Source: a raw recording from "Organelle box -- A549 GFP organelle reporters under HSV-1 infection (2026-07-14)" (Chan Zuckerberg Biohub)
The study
Live human lung adenocarcinoma cells (A549), each well carrying one GFP-tagged organelle marker (NCLN, EDC4, ATG101, MAP1LC3B, PNPLA2 or ATP1B3), are left uninfected or infected with mCherry-tagged herpes simplex virus 1 (HSV-1) at MOI 3 and imaged by spinning-disk confocal every 3 h.

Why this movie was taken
It is one field of many in a systematic collection, not chosen for what it shows. This is infected well D4; the MAP1LC3B set has 32 infected fields (wells C4, D4) and 18 uninfected control fields (A4, B4). Top left: GFP-MAP1LC3B, a marker for autophagosomes, maximum projection that may not span the cells' whole depth. Top right: label-free phase, one plane. Bottom left: viral mCherry, which fills infected cells, one plane. Bottom right: Hoechst (DNA), one plane. Six frames, at 0, 3, 6, 9, 12 and 15 h after virus addition; 0.351 µm per pixel. Fluorescence is reduced in size and shown at gamma 0.7 with fixed contrast; the brightest parts can saturate. There is no bleaching, drift or focus correction. Cells can move, divide or detach unseen between frames.

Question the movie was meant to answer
Over 15 h after virus addition, do the GFP-MAP1LC3B signal, cell shape, viral mCherry and Hoechst-stained nuclei change, and if so when and in which cells?

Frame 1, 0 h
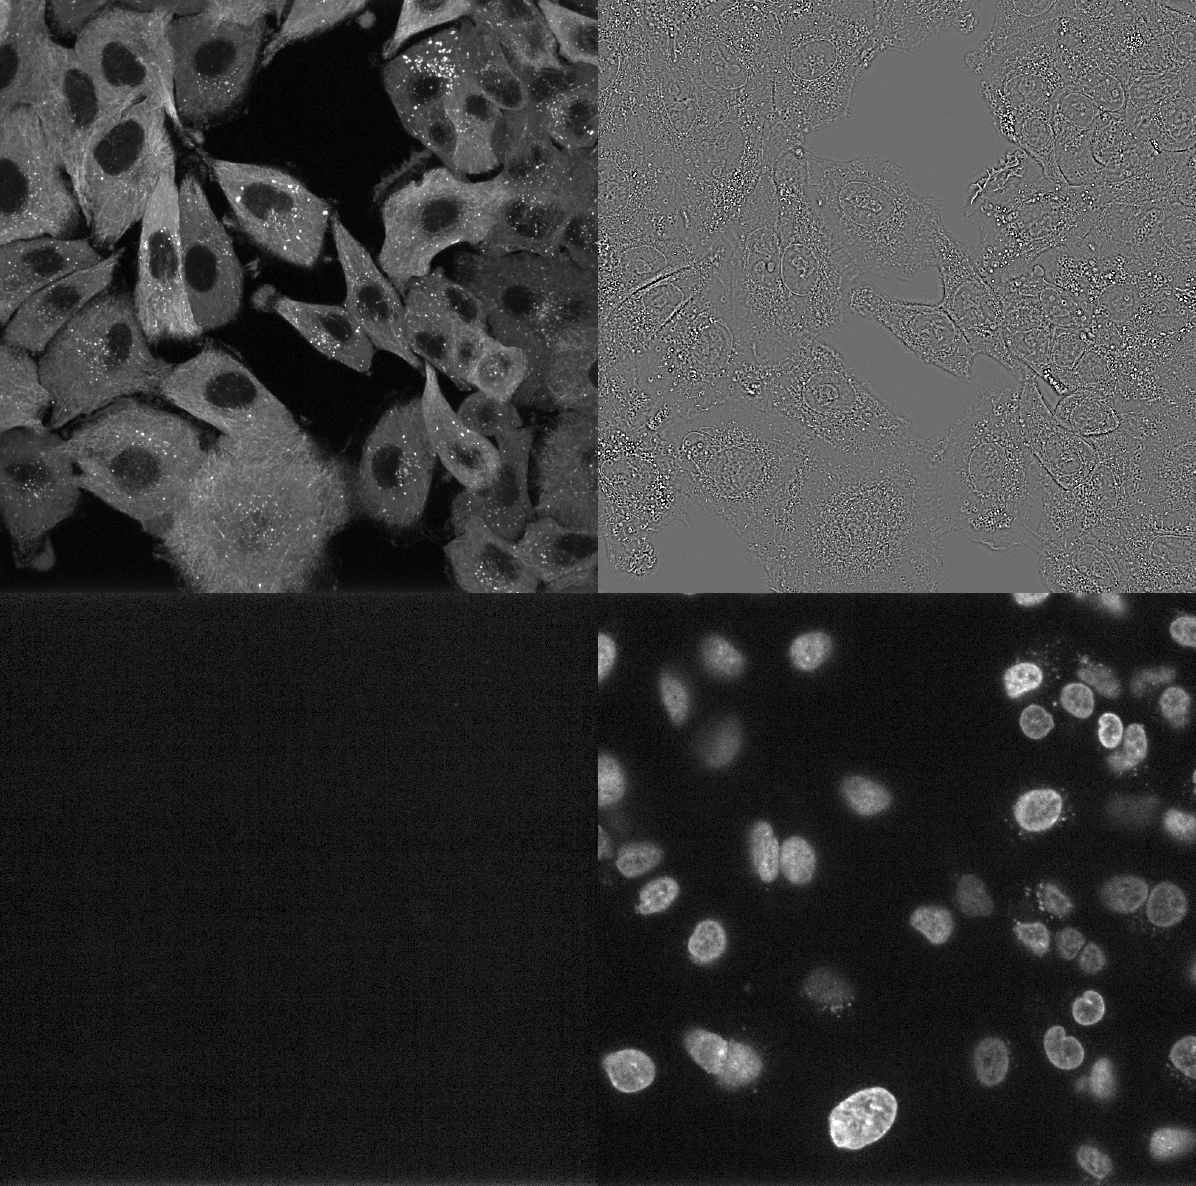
These A549 epithelial cells use MAP1LC3B (LC3) to build autophagosomes, the double-membrane vesicles that enclose cytoplasm and deliver it to lysosomes. Soluble LC3 is spread through the cytoplasm; when autophagy is induced, it is joined to lipid on the growing membrane, so the GFP tag gathers into puncta. Puncta report autophagosome number, not flux, because they rise with faster formation or with slower clearance. In other work, HSV-1 triggers autophagy through PKR in fibroblasts and neurons, and its ICP34.5 protein binds Beclin 1 and suppresses it there, yet ICP34.5 had no such effect in corneal epithelial cells (PMC9655901). Which outcome holds in A549 cells is therefore open, and the experiment asks what LC3 does as viral genes switch on.

At 0 h the cells appear to be in their basal state. Most hold LC3 diffusely in the cytoplasm and at lower levels in the nucleus, with a modest number of puncta, often beside the nucleus. One cell in the upper right cluster has many more, so baseline autophagy already varies. Fine filaments of LC3, clearest in the large spread cell, probably reflect its known binding to microtubules. The cells are flat and attached, with open gaps between islands, and their nuclei are intact and in interphase; the spread cell's oversized nucleus is probably polyploid. No viral mCherry is detectable, as expected before virus entering now could express its genes.

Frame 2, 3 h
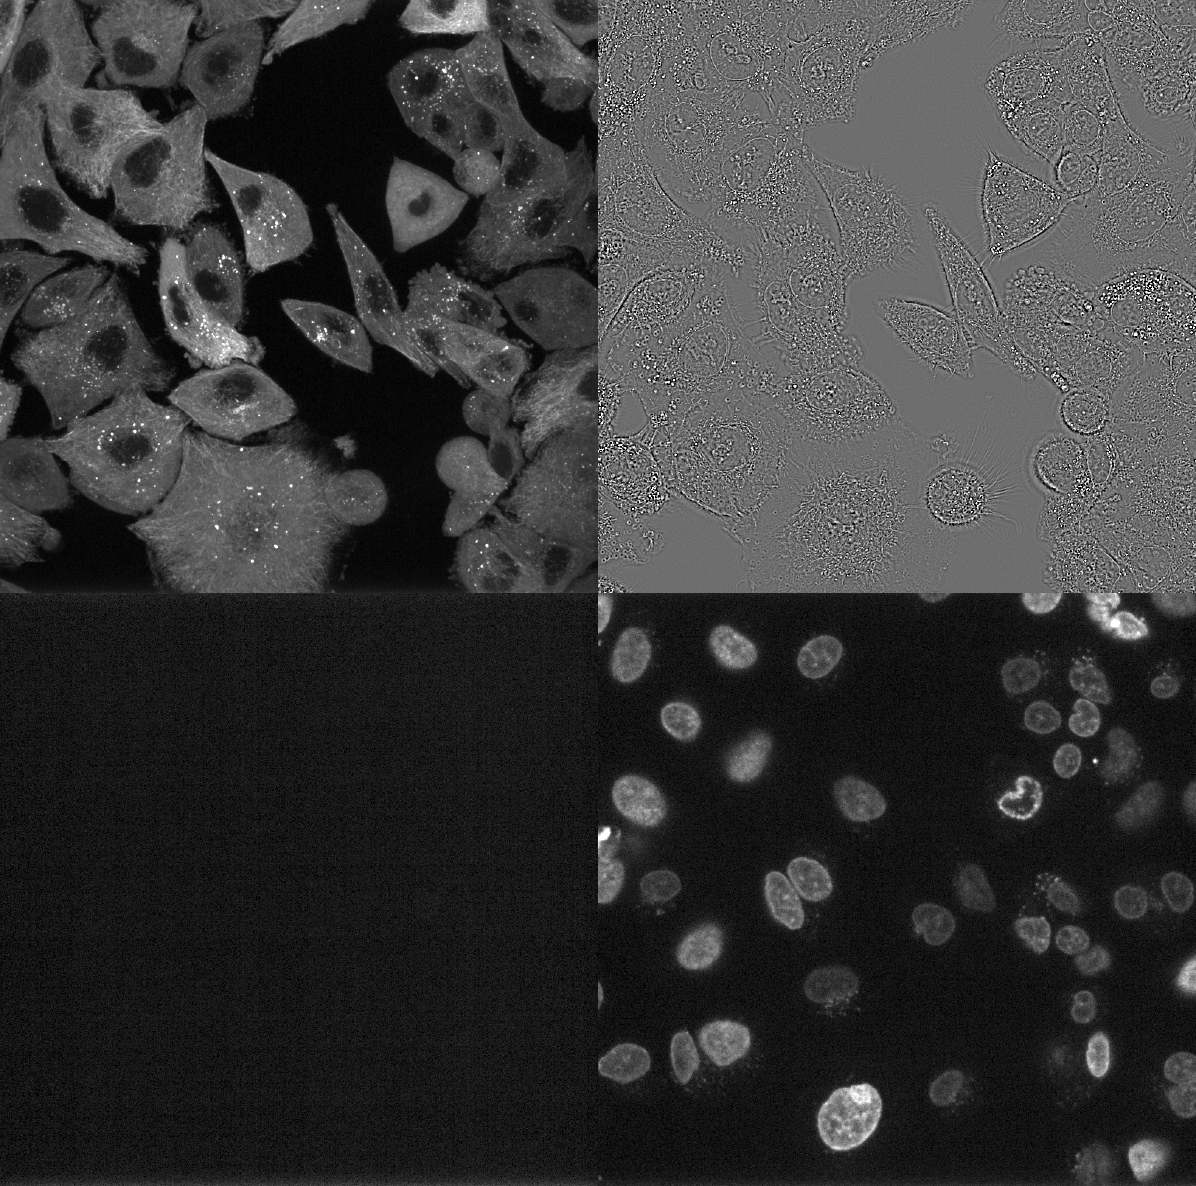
A few cells now hold larger, brighter autophagosomes, before any viral mCherry is detectable. LC3 gathers into such puncta in the giant spread cell and the neighbour to its left, where they circle the nucleus. This could mean more autophagosome formation, vesicle fusion or slower lysosomal clearance. The change is not field-wide: puncta per cell area are about level with the start. In uninfected wells, however, they drop by a fifth to two fifths over these 3 h, so infected cells may be failing to settle to a lower basal level.

Adhesion is weakening in a subset of cells. The cell beside the giant one has pulled into a ball, leaving retraction fibres, and several on the right have also rounded. The balled cell's Hoechst-stained nucleus shows no condensed chromosomes, so mitosis is unlikely to explain it. Uninfected cells spread over the same interval, so early HSV-1 cytopathic change is likelier than handling stress. In fibroblasts, incoming virions deliver vhs, which starts cutting host mRNA at once (PMC7925104), so the cell could respond before a reporter matures.

One cell has contracted into a triangle with diffuse LC3 and almost no puncta, while its DNA forms a beaded rim around an indented nucleus. This may be prophase-like condensation, virus-driven chromatin margination or apoptosis. Missing mCherry does not exclude infection, since the reporter must be expressed and mature.

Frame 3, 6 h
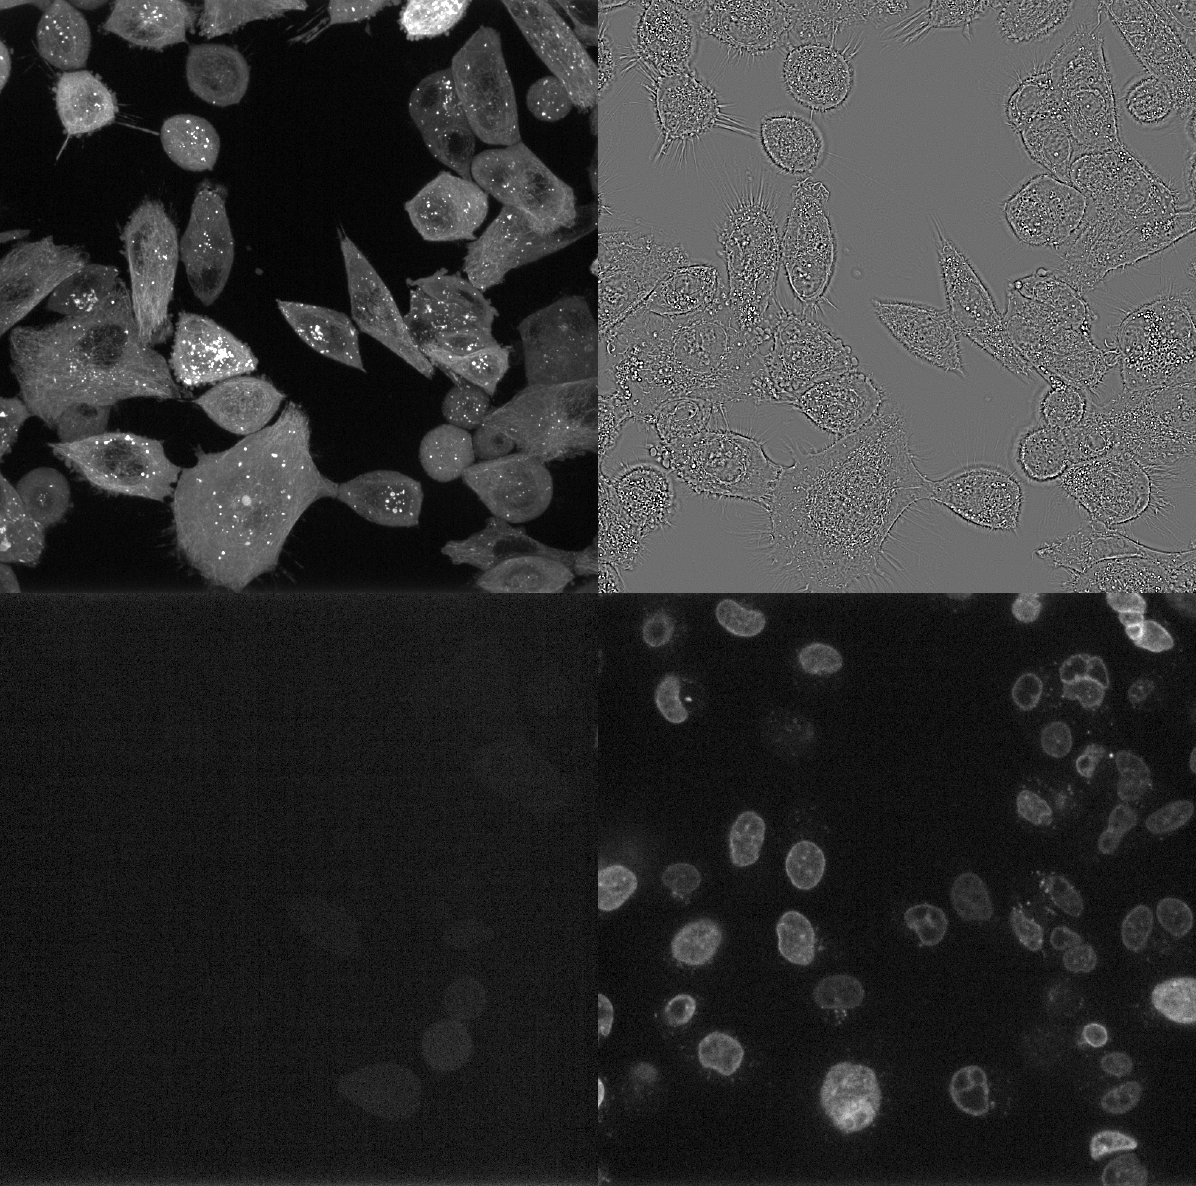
Viral gene expression has now become detectable: faint mCherry fills the cell beside the giant one and two round cells to its right, and is weaker in the short spindle cell and several cells of the upper right cluster. In the giant cell's neighbour and the spindle cell, the nuclei also show Hoechst-poor hollows. HSV-1 replication compartments, which displace host chromatin, are a likely cause, though nucleoli also stain weakly.

Adhesion is failing more widely. The upper-left sheet has opened into contracted cells trailing retraction fibres, the giant cell has withdrawn its margin, and cells that covered about 73% of the field at 3 h now cover 55%. The number of nuclei holds, so the cells contract rather than leave. Many lack detectable mCherry, but uninfected cells keep spreading at this stage, so infection below detection, or signals from infected neighbours, is likelier than culture stress. The cell balled up at 3 h has partly respread, so its rounding was reversible.

LC3 puncta have grown or clustered in several cells, including that mCherry-positive neighbour; contraction concentrates them too. The densest puncta fill a contracted cell without detectable mCherry, so autophagosome load does not simply follow reporter level. The cell where the beaded-rim nucleus sat now has puncta and more even chromatin. If it is the same cell, apoptosis is unlikely, and the reversal also fits viral margination poorly.

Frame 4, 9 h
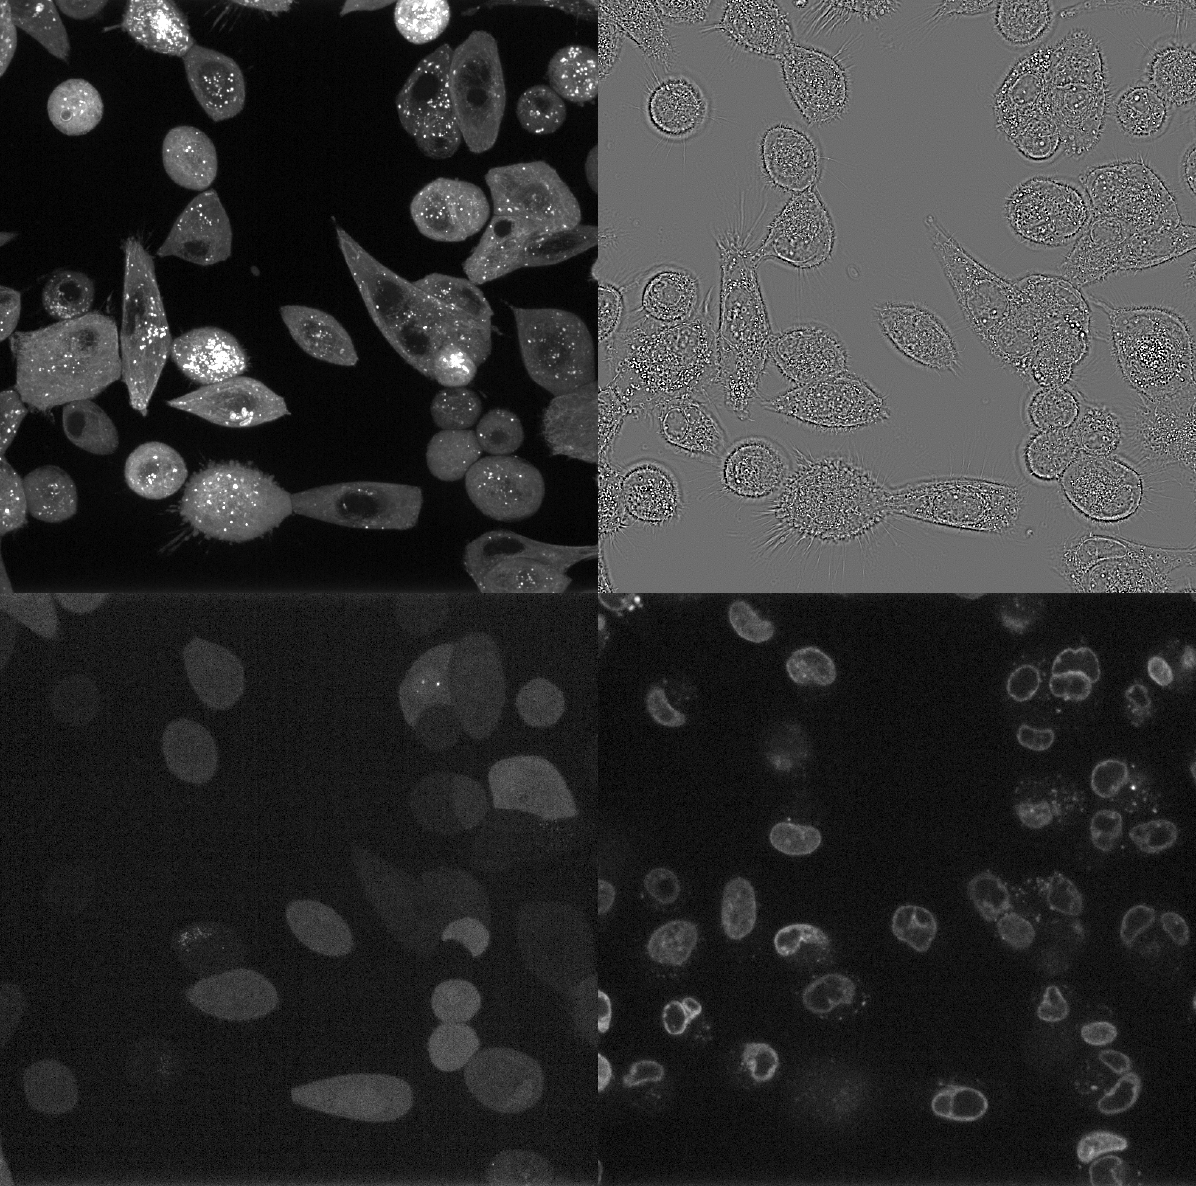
HSV-1 gene expression has spread and strengthened: mCherry now fills somewhat under half of the cell-covered area, including the cell directly above the giant cell, which showed none at 6 h. Its uneven strength suggests that the cells entered productive infection at different times.

Nuclear remodelling has become widespread. About six in ten measured nuclei now have less DNA stain in the core than at the rim, against about two in ten at 6 h and almost none in uninfected wells. The hollows in the giant cell's right-hand neighbour have enlarged until chromatin forms a rim and a septum, and LC3 is also depleted there. This growth favours replication compartments over nucleoli. The LC3-packed cell now has crescent-shaped chromatin despite weak mCherry, which appears first as granules near that crescent.

Autophagosome responses diverge. The giant cell's mCherry-positive neighbour and the short spindle cell have each lost about two thirds of their punctate LC3. ICP34.5 or Us11 blocking new formation while lysosomes clear old vesicles would fit, as would host shutoff limiting new LC3; the movie reports neither. But the newly positive cell has gained a bright cluster, and the packed cell remains loaded, so viral expression does not impose one LC3 state.

The giant cell has contracted into a dome trailing retraction fibres, still without detectable mCherry, so early infection remains possible.

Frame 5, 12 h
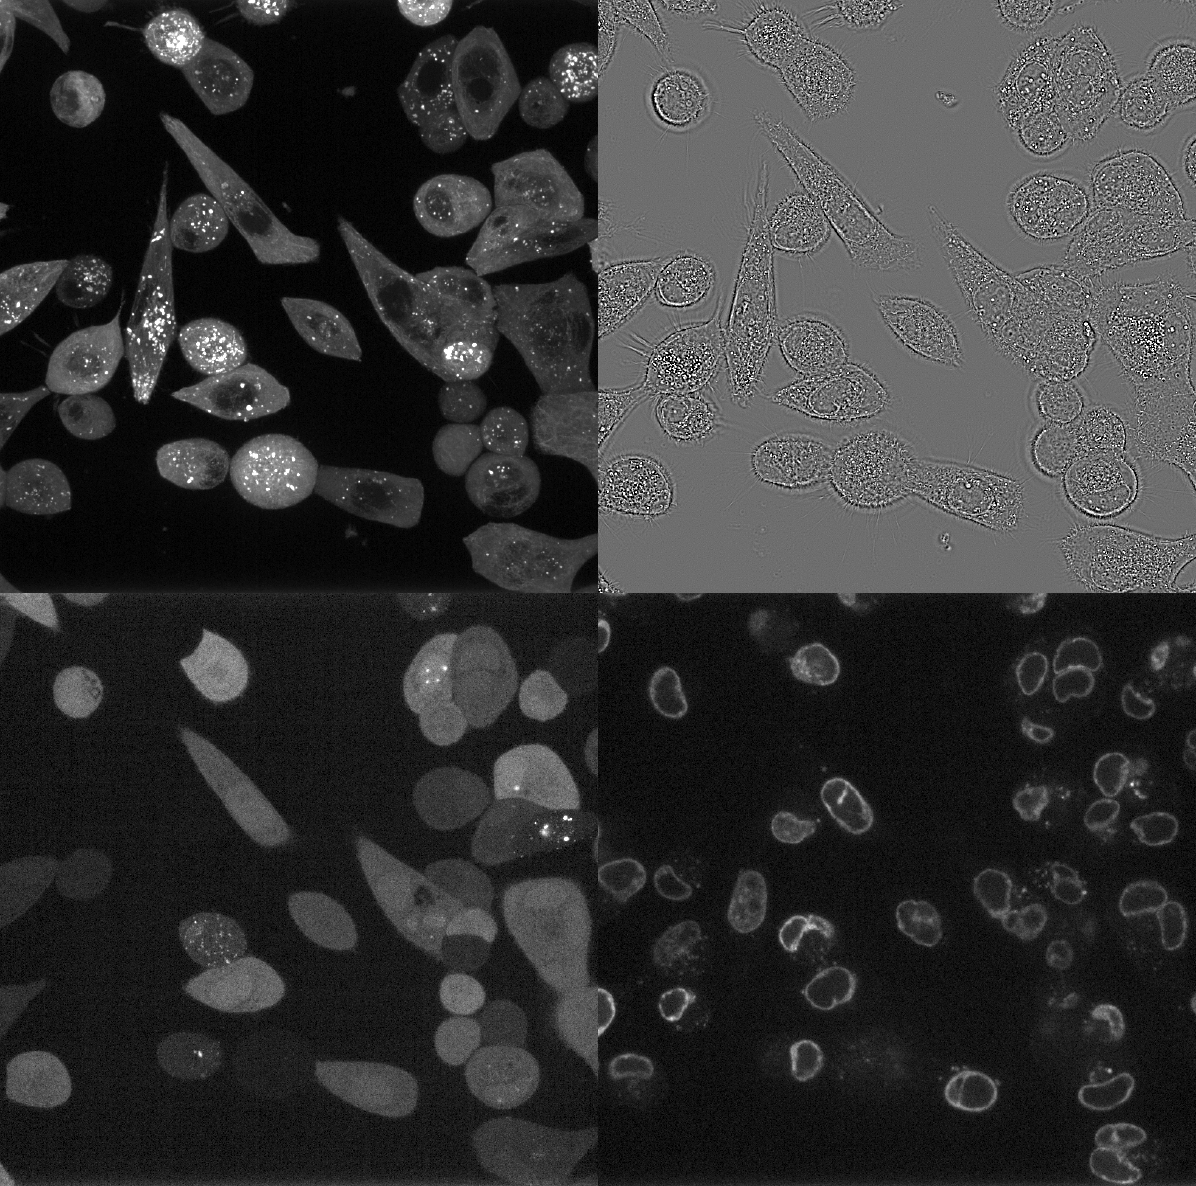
HSV-1 infection is now advanced in most cells: mCherry has strengthened almost everywhere and covers roughly four fifths of the cell area. Chromatin is pushed still more sharply into a thin rim in many positive nuclei, consistent with replication compartments filling the interior.

The newly positive cell above the giant one has lost its bright cluster, keeping a few large round bodies as its mCherry rose and its nucleus hollowed. It thus follows the giant cell's right-hand neighbour and the short spindle cell, consistent with suppressed formation and continued clearance or fusion. Even the packed cell, still among the most loaded, has begun to thin: its bright clump has broken into separate puncta as its mCherry rose, so it looks delayed rather than exempt. Conversely, the tall spindle at left, which had filled with puncta by 9 h, holds still more, without detectable mCherry and with evenly filled chromatin, so it may be uninfected or early in infection.

Rounding still does not track expression. The giant cell is now a smooth ball with mCherry barely above background; its brighter LC3 partly reflects projection through a thicker cell. Above, a round mCherry-positive cell appears to have respread into an elongated one, while its mCherry-negative neighbour rounded. Total cell cover has stopped falling, so the wave of contraction is largely over.

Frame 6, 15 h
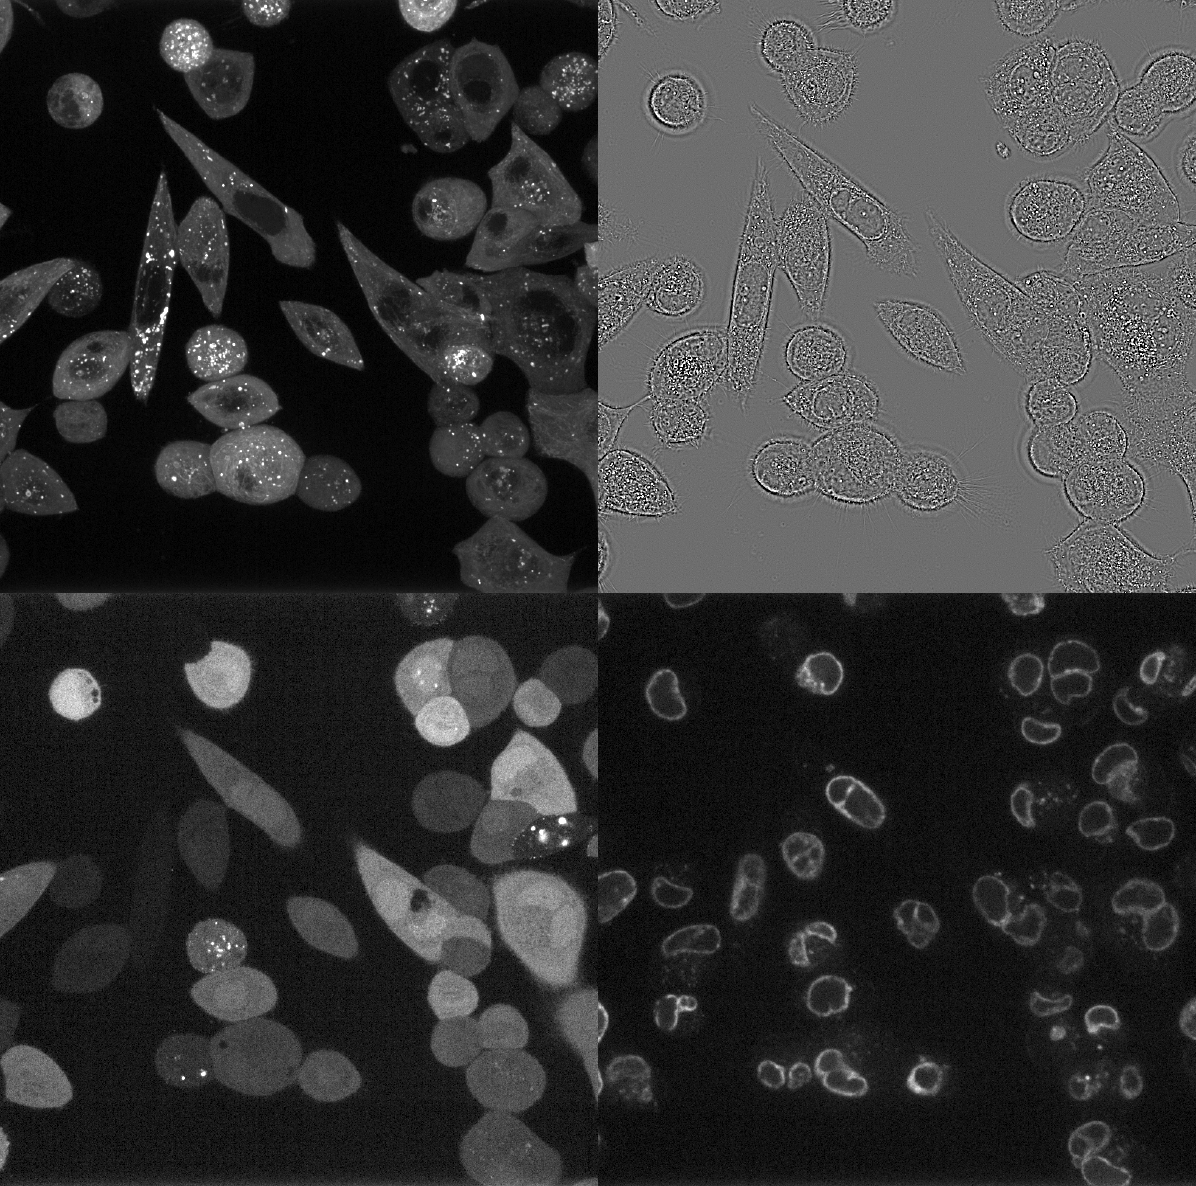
HSV-1 gene expression has now reached the late cells. The giant cell, barely positive at 12 h, fills with mCherry and its chromatin forms rims around hollows, while its large, bright LC3 bodies give way to smaller puncta of similar number. Its punctate signal falls by about a third and its diffuse LC3 by about 15%. The round cell beside the tall spindle respread, gained faint mCherry and nuclear hollows, and lost about two fifths of its punctate LC3. Both repeat the order seen in earlier cells, strengthening the case that autophagosome load falls after viral genes switch on. Flux is unmeasured, and the dimming diffuse LC3 means that host shutoff or bleaching could contribute.

The tall spindle now has very faint mCherry and hollowing chromatin, so early infection is likelier than the uninfected state I allowed at 12 h. Its puncta have clustered, suggesting that LC3 accumulates before strong expression in some cells.

The packed cell keeps many puncta but has lost about a third of its punctate signal since 9 h. Its mCherry spots have brightened; they do not coincide detectably with LC3 puncta, though acid-quenched GFP would hide reporter in lysosomes. The LC3-rich cell at the top still lacks clear mCherry. Positive cells retain diffuse mCherry, and the number of nuclei has not fallen, so widespread lysis has not begun.

